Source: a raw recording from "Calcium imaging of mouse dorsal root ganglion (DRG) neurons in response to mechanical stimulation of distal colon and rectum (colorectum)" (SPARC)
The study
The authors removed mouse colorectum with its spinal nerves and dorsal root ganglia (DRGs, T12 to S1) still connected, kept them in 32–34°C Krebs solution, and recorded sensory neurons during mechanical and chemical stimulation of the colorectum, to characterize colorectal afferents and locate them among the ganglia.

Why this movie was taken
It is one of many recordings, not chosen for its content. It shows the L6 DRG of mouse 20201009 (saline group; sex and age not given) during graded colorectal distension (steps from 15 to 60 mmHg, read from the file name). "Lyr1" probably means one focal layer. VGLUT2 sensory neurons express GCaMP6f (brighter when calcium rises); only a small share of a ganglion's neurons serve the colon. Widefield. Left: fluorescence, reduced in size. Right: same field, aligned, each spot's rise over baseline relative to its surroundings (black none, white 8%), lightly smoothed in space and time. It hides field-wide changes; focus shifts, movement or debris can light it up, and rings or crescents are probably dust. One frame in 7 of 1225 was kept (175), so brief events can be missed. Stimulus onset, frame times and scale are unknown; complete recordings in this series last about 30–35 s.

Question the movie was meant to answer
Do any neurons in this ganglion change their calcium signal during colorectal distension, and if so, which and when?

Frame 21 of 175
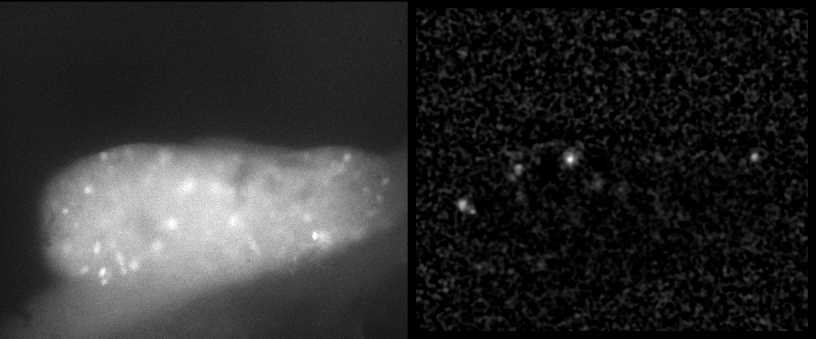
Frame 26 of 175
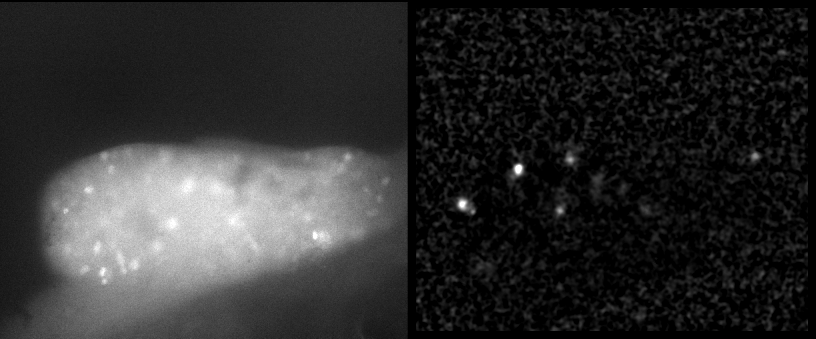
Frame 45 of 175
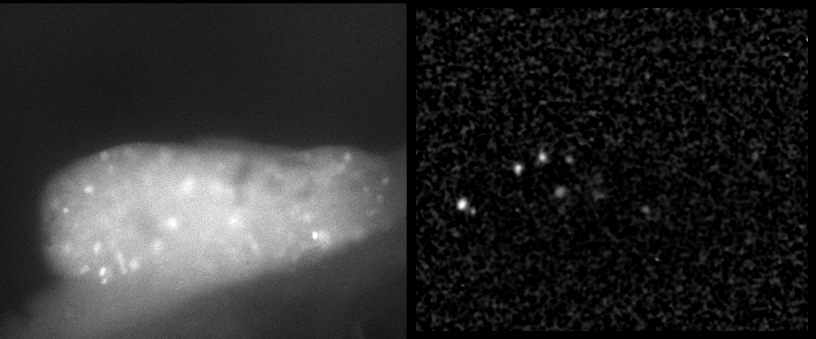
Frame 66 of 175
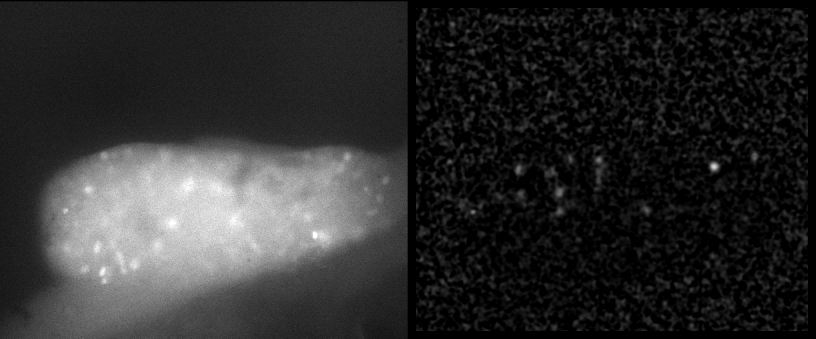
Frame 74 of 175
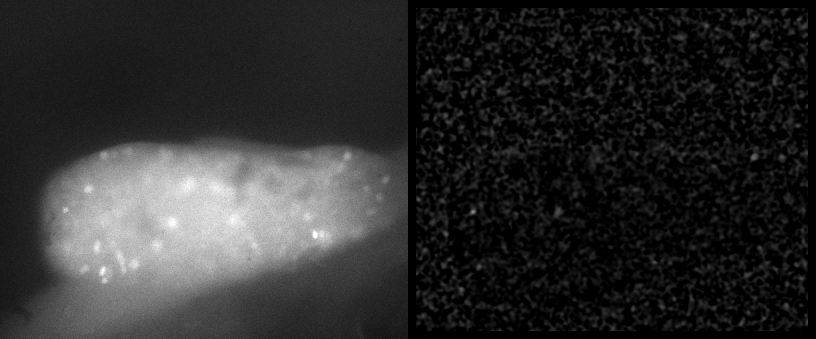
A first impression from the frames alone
The largest displacement replaces several responders instead of adding to them. Simple threshold recruitment predicts that cells active at small steps stay active at larger ones. Here the cell beside the upper edge cell is strong at 60–66 and 95–98 but only modest or absent during the fourth displacement, when a different cell nearer mid-ganglion dominates (108–115). The deep holdout is strongest at 95–106 and fades during the fourth displacement. Afferents tuned to intermediate stretch, desensitization from earlier steps, depolarization block, or contraction-driven endings could explain this. The fourth displacement also has the worst misalignment, so some losses could be focus changes.

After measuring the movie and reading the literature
Some gut-stretch neurons fade at strongest stretch
During stepwise stretching of a mouse colon, 10 of 12 neurons that answered weaker steps still showed some signal early in the largest step, but only 6 of 12 kept it to the end; why the others faded cannot be told from a single rising series.

What this recording cannot settle comes first. The steps only ascend, pressure is not recorded, and the same cells are not visible in the second run. The cause of any drop-out is therefore untested.

Colorectal afferents are usually sorted by the weakest distension that excites them. The first reader saw several neurons drop out at the largest tissue displacement while another took over. The displacement, read from the alignment border, has four steps of about 2, 4, 6.5 and more than 10 pixels; the third is only half as long as the fourth.

The named cells do behave roughly as described. The cell beside the upper edge cell (F) averages 3.6% and 4.0% in steps 2 and 3, then 2.5% early and 0.4% late in step 4; the deep cell (M) peaks just after step 3 and is low in step 4; E averages 11.5% early in step 4. But replacement is too strong a word. Of 12 earlier responders, 10 are still detectable early in step 4 and 6 late. E was already active in step 3, and J, O and R also grow. B and P are absent but weak, and B depends on ROI size.

Focus is not enough for F. Step 4 costs static spots about 20% of their contrast, yet an injected step-2-sized signal would be recovered at 5.0%, or 2.6% if heavily blurred, against 0.7% seen. When the tissue returns, F leaves no after-signal, unlike after steps 2 and 3. The loss survives different ROI sizes, the panel as deposited and half the frames.

The cause is less clear than the loss. Cells I and B decline within steps 2, 3 and 4, as adapting fibres would. F and M do the opposite: they climb within steps 2 and 3. Measured from just before step 4 they show no clear new response, so their early step-4 signal may be leftover activity from step 3. Two of four faders fit adaptation and two do not; I give it 35%. Wall contraction, coincidental spontaneous activity, short recovery time, spike failure and middle-stretch tuning remain possible. Spontaneous activity is plentiful: cell A returns after the last step, and many Lyr2 cells ignore the steps.

In five other movies one S1 neuron loses its response across steps 2 to 4; single-step cells in three others look like isolated bursts.

The nearest paper, from the same laboratory, classes L6 cells by lowest effective pressure; I found no drop-out class in the passages read. Fast adaptation is known in colorectal afferents, and bladder afferents that plateau or are inhibited have been described. I regard this as a real loss in a few cells, probably of an ordinary kind.

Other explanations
1. Contraction-driven endings or spontaneous activity coinciding with steps, ~25%. For: F and M rise late and outlast step 3; A comes back on at ~148-175 with little displacement; G fires outside steps; many Lyr2 cells ignore steps. Against: F and B switch on with two steps each; locking p 0.04 and 0.006, uncorrected.
2. True tuning to intermediate stretch, ~12%. For: F, B, M prefer middle steps; F and M have no clear new step-4 response with a pre-step baseline. Against: one ascending run, no same-cell repeat; I is not tuned to the middle.
3. Focus, alignment or local-background effect alone, ~12%. For: contrast falls ~20% only in step 4, surface edges smear beside F, B depends on ROI size. Against, for F: injection recovery, missing tail, E bright in the same strip.
4. Depolarization block or spike failure at high drive, ~8%. Compatible with F; no direct test possible.
5. Shared after-effect of the short gap before step 4 (about 8 frames, against ~20 before step 3), ~8%. Order and recovery time are confounded with step size.

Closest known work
Nearest: PMC6513768 (opened in passages): same lab, same L6 preparation and steps, 718 L6 afferents classed by threshold. Left as new: only a description of a few cells in one recording that do not keep responding to the end of the top step.
PMC7991386 (opened): source paper, same scheme.
PMC6288476 (opened in passages): splanchnic muscular afferents adapt faster than pelvic ones and mesenteric afferents adapt rapidly; firing recordings, and L6 belongs to the slower-adapting pelvic pathway.
PMC13254814 (opened in passages): bladder afferents that plateau, and an occasional constitutively firing class inhibited by noxious stimuli; other organ.
PMC10105732 (opened in passages): DRG calcium during distension in Methods; no matching result in passages read.
PMC12401814, PMC4676135: abstracts only.

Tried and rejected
First registration call failed on an argument. Residual shift of the pre-aligned panel is not the displacement; the border is. Lyr1 and Lyr2 as simultaneous planes: rejected, onsets of steps 1 and 3 differ by ~12 frames. Step-4 defocus toward the Lyr2 plane: not supported, correlation falls 0.774 to 0.70. Defocus alone erasing F: not supported. My first draft's claim that F's step-4 onset response favours adaptation: withdrawn, it depends on baseline. C and D dropped from the count for drift. Edge artefacts in other movies, e.g. S1 (301,14), not used. Nine searches found no report of colorectal afferents dropping out at the highest step.

Could processing produce it? The right panel subtracts surroundings and smooths, and ROI positions were chosen from its maximum projection, so the cell count is a selection of visible cells. Traces came from the left panel; F's fall survives the panel as deposited, three ROI sizes and odd or even frames. Keeping one frame in 7 can miss brief events but does not easily create a loss lasting many kept frames. Widefield light from other depths can dilute or mix signals and was not excluded.

